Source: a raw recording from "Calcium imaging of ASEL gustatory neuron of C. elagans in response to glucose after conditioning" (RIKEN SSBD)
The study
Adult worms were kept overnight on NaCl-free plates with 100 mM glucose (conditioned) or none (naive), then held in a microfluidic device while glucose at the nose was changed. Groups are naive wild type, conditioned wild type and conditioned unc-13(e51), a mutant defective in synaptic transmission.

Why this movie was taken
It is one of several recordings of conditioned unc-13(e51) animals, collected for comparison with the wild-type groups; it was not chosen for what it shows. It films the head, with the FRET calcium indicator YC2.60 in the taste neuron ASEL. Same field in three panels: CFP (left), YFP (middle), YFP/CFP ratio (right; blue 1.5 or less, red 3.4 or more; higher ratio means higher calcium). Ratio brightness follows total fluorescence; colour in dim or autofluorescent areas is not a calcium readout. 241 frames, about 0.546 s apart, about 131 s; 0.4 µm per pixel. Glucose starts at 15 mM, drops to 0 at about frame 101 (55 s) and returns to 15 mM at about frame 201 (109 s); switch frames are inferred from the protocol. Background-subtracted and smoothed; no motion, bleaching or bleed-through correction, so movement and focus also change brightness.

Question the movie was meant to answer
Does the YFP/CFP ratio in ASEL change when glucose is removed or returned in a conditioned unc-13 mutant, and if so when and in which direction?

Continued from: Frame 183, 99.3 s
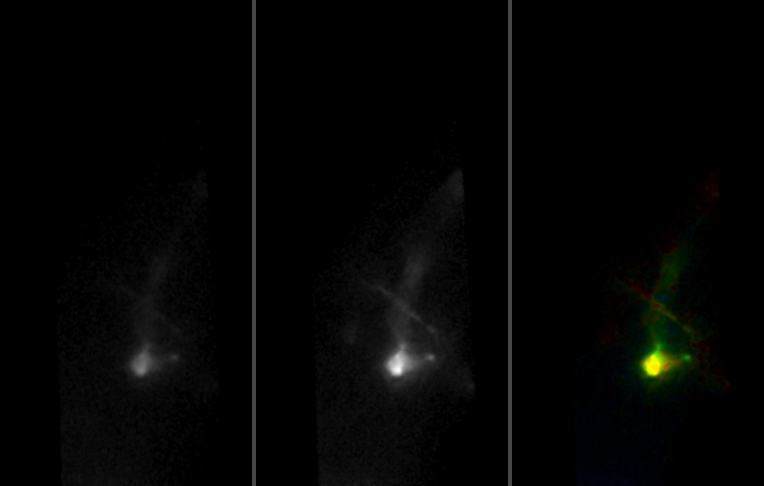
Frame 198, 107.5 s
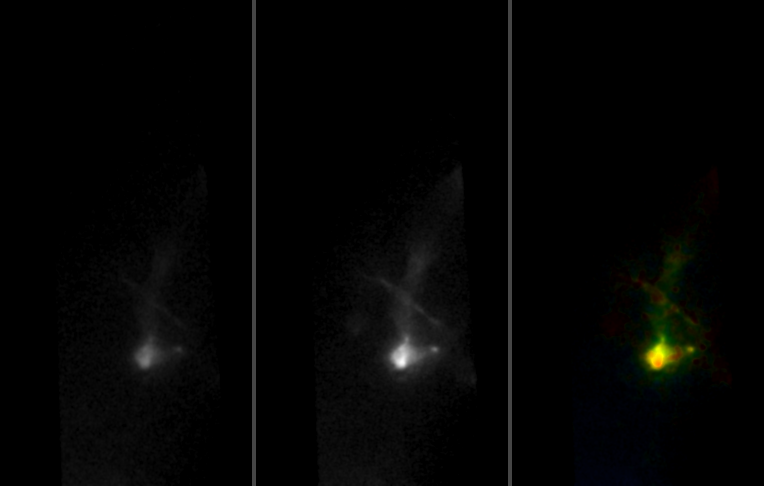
ASEL's calcium completes its recovery and returns to the high plateau while glucose is presumably still absent. The soma's ratio, already 2.97 at 99.3 s, reaches 3.0 by 101.0 s and then stays between about 3.0 and 3.1 through 107.5 s, with CFP dim and YFP bright, the pattern expected from greater energy transfer in YC2.60. The head moves slightly farther backward at first, then eases toward the nose. The ratio stays level through both, so movement is not shaping it. The axon start and nerve-ring axon drift upward a little, but they are too faint to add much.

A recovery over about 3 to 4 s, ending at the same level as the plateau before the dip, suggests that influx and clearance settle back to the same balance, as expected if the drive lasted through the dip.

The inferred return of glucose is about 1.5 s away and no decline has begun. A fall from this steady level just after the switch would be more informative than one during a dip, but only if it goes below the earlier troughs and stays there.

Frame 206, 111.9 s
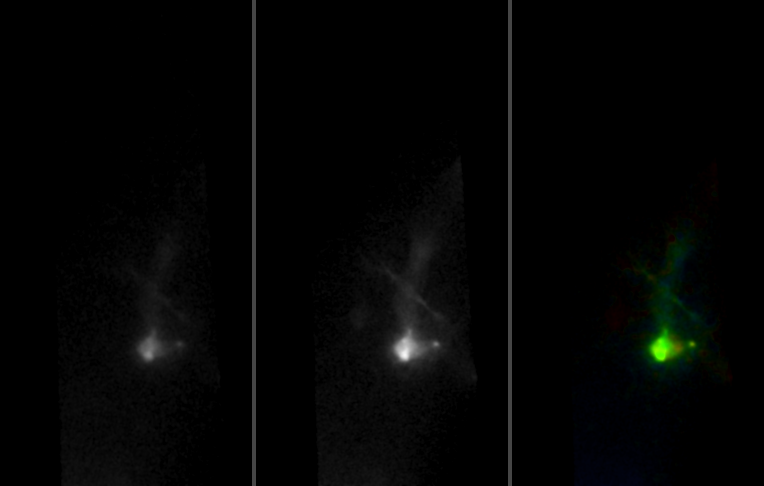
ASEL's calcium begins to fall just after the inferred return of glucose. The soma's ratio is still about 3.05 at 109.2 s, 2.93 at 109.7 to 110.3 s, 2.78 at 111.3 s and 2.64 by 111.9 s, still above mid-scale. The nerve-ring axon and dendrite fall with the soma, the thin axon apparently faster, as its high surface-to-volume ratio would allow. That fits repolarisation of the whole cell that shuts voltage-gated influx and leaves pumps to clear the cytosol. The processes are dim, but the bright soma should be little affected by a background offset, and its CFP brightens as YFP dims. The head's slow drift toward the nose is too gradual to explain the drop.

Coming within about 1 to 2 s of the switch, the fall suits glucose restoring an inhibition that its removal had lifted, probably within ASEL since UNC-13 is impaired. Yet it is no faster than the falls near 64 to 70 s and 95 s with glucose presumably absent. The level is now below the shallow troughs near 81 and 97 s but not the deep one near 71 s. Only a lasting return toward the original baseline would favour suppression.

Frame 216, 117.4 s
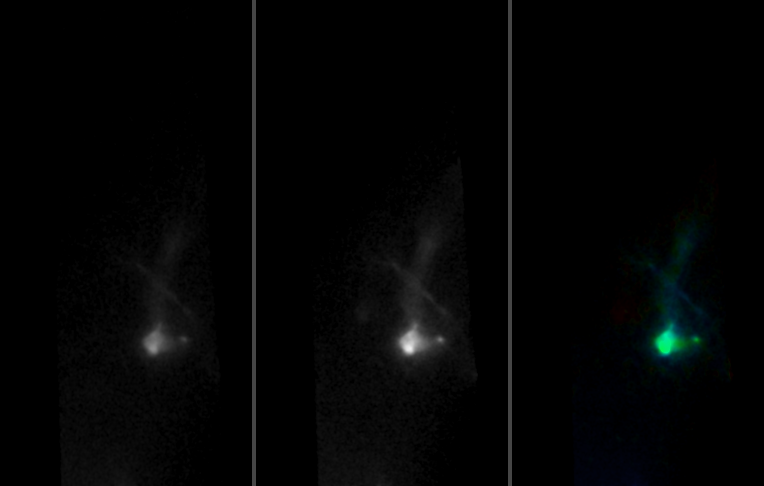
ASEL's calcium keeps falling after the presumed return of glucose, without the rebound that ended earlier dips. The soma's ratio declines from 2.64 at 111.9 s to 2.23 by 117.4 s, slightly below even the deepest trough seen without glucose and about 70% of the way from the plateau to the level before removal. The dendrite and nerve-ring axon shift downward too, fitting a whole-cell repolarisation, though both remain dim. The head eases toward the nose by about half a soma width, too gradual a movement to explain the fall.

A smooth decline over more than 5 s suggests that voltage-gated influx is largely off while pumps such as PMCA and SERCA clear the cytosol, with slow calcium release from YC2.60 stretching the tail. The fall near 95 s stopped well above mid-scale, as if a lasting drive remained; now that drive seems to be lifting too. This strengthens the case that glucose suppresses ASEL, probably without normal UNC-13-dependent input. But the cell fell almost this far near 71 s and then recovered, so one trial cannot exclude a spontaneous end to the activity.

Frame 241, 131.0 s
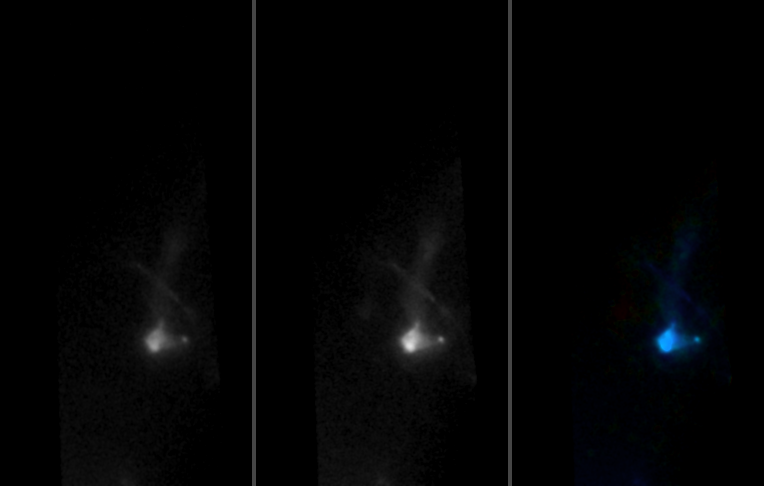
ASEL's calcium returns to about its opening level by the end of the recording, with no fresh rise in about 22 s of presumed glucose. The soma's ratio falls from 2.23 at 117.4 s to about 1.9 by 125 s and 1.78 at 131.0 s, slightly below the 1.9 just before removal and equal to the first frames. The soma moves only slowly, by less than half its width, and both CFP and YFP end close to their starting brightness, so bleaching is not behind the return. The dendrite and nerve-ring axon decline too, though both remain dim.

From about 111 s the decay slows smoothly, with a time constant near 10 s. That suggests that voltage-gated influx stays largely off while pumps restore resting calcium, with YC2.60's slow calcium release probably stretching the tail.

So in this animal ASEL's ratio rose at glucose removal, fluctuated at high levels, and fell after glucose returned. Lasting quiet favours glucose suppressing ASEL without normal UNC-13 function, but peptides, gap junctions, osmotic effects and a spontaneous end remain possible in one trial.

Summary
ASEL senses chemicals through its ciliated dendrite at the nose and carries the signal along its axon into the nerve ring. Depolarisation lets calcium into the soma, where YC2.60 reports it as a higher YFP/CFP ratio; pumps then restore rest. In salt sensing, ASEL is an ON cell.

In steady 15 mM glucose, the soma's ratio stayed between about 1.65 and 1.97, with a small rise at about 7 to 10 s and a slow climb from 18.6 s to about 50 s. At glucose removal it left baseline between 54.6 and 55.1 s, passed 3.2 by 58 s and peaked at 3.3 near 63 s. It then fell to 2.3 at 71 s, recovered to about 3.0 within 4 s and stayed near there, with two shallow dips to about 2.8 near 81 and 97 s. Every trough stayed above the pre-removal level. After glucose returned, it began to fall at about 109.7 s and decayed with a time constant near 10 s to its opening level by 131 s.

This suggests that glucose holds ASEL down and its removal releases sustained, unsteady calcium influx, probably without normal UNC-13-dependent input.

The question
Yes: the ratio rises at glucose removal and falls after its return. The soma reads 1.96 at 54.6 s, 2.24 at 55.1 s and 2.61 at 55.7 s. CFP dims while YFP brightens, as energy transfer predicts and movement does not. The ratio is about 3.05 at 109.2 s, 2.64 at 111.9 s and 1.78 at 131.0 s, with both channels back near their starting brightness.

The movie answers clearly on direction and timing of the rise. Two other conditioned unc-13 recordings rose at the same moment and a third a few seconds later. A conditioned and a naive wild type also rose at that moment, the naive one less. A chance coincidence is therefore unlikely, though flow and osmotic effects remain, since no recording has a sham switch. The fall is less secure: here it was no faster than earlier unplanned falls, and in one other mutant the decline began about 10 s before the inferred return. All five ended near or below their own baselines, which is the better evidence for an effect of glucose return.

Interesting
1. Calcium fluctuates while glucose is absent, with one deep trough and two shallow ones rather than a regular rhythm. The cell may alternate between influx and inactivation on a lasting depolarisation. I am confident of the fluctuations, not of the mechanism; one of the other mutants fluctuated strongly, while the other two mostly held a plateau. Longer glucose-free recordings and loss of egl-19, which ASEL needs for its salt depolarisation while unc-2 is dispensable (PMC6401061), would test it. Unc-13; unc-31 doubles, which also impair peptide release, would test outside drive.

2. Small rises occur in constant glucose. They may be spontaneous ASEL activity that does not need normal UNC-13, or baseline drift. The slow climb partly tracks head position, but the same position gave about 1.78 at the start and 1.9 or more from 45 s, so movement does not fully explain it. My confidence is low to moderate. Long constant-glucose recordings alongside a calcium-insensitive reporter would separate these.

3. The nerve-ring axon ends with a lower ratio than at the start, about 1.5 to 1.7 against 1.9 to 2.2, whereas the soma returns to its initial level. Axonal calcium might undershoot after glucose returns, perhaps lowering transmitter release. My confidence is low, because half or more of the signal at so faint a fibre is surrounding haze, and the head has moved. Confocal imaging with a brighter axonal indicator and repeated glucose steps would test it.

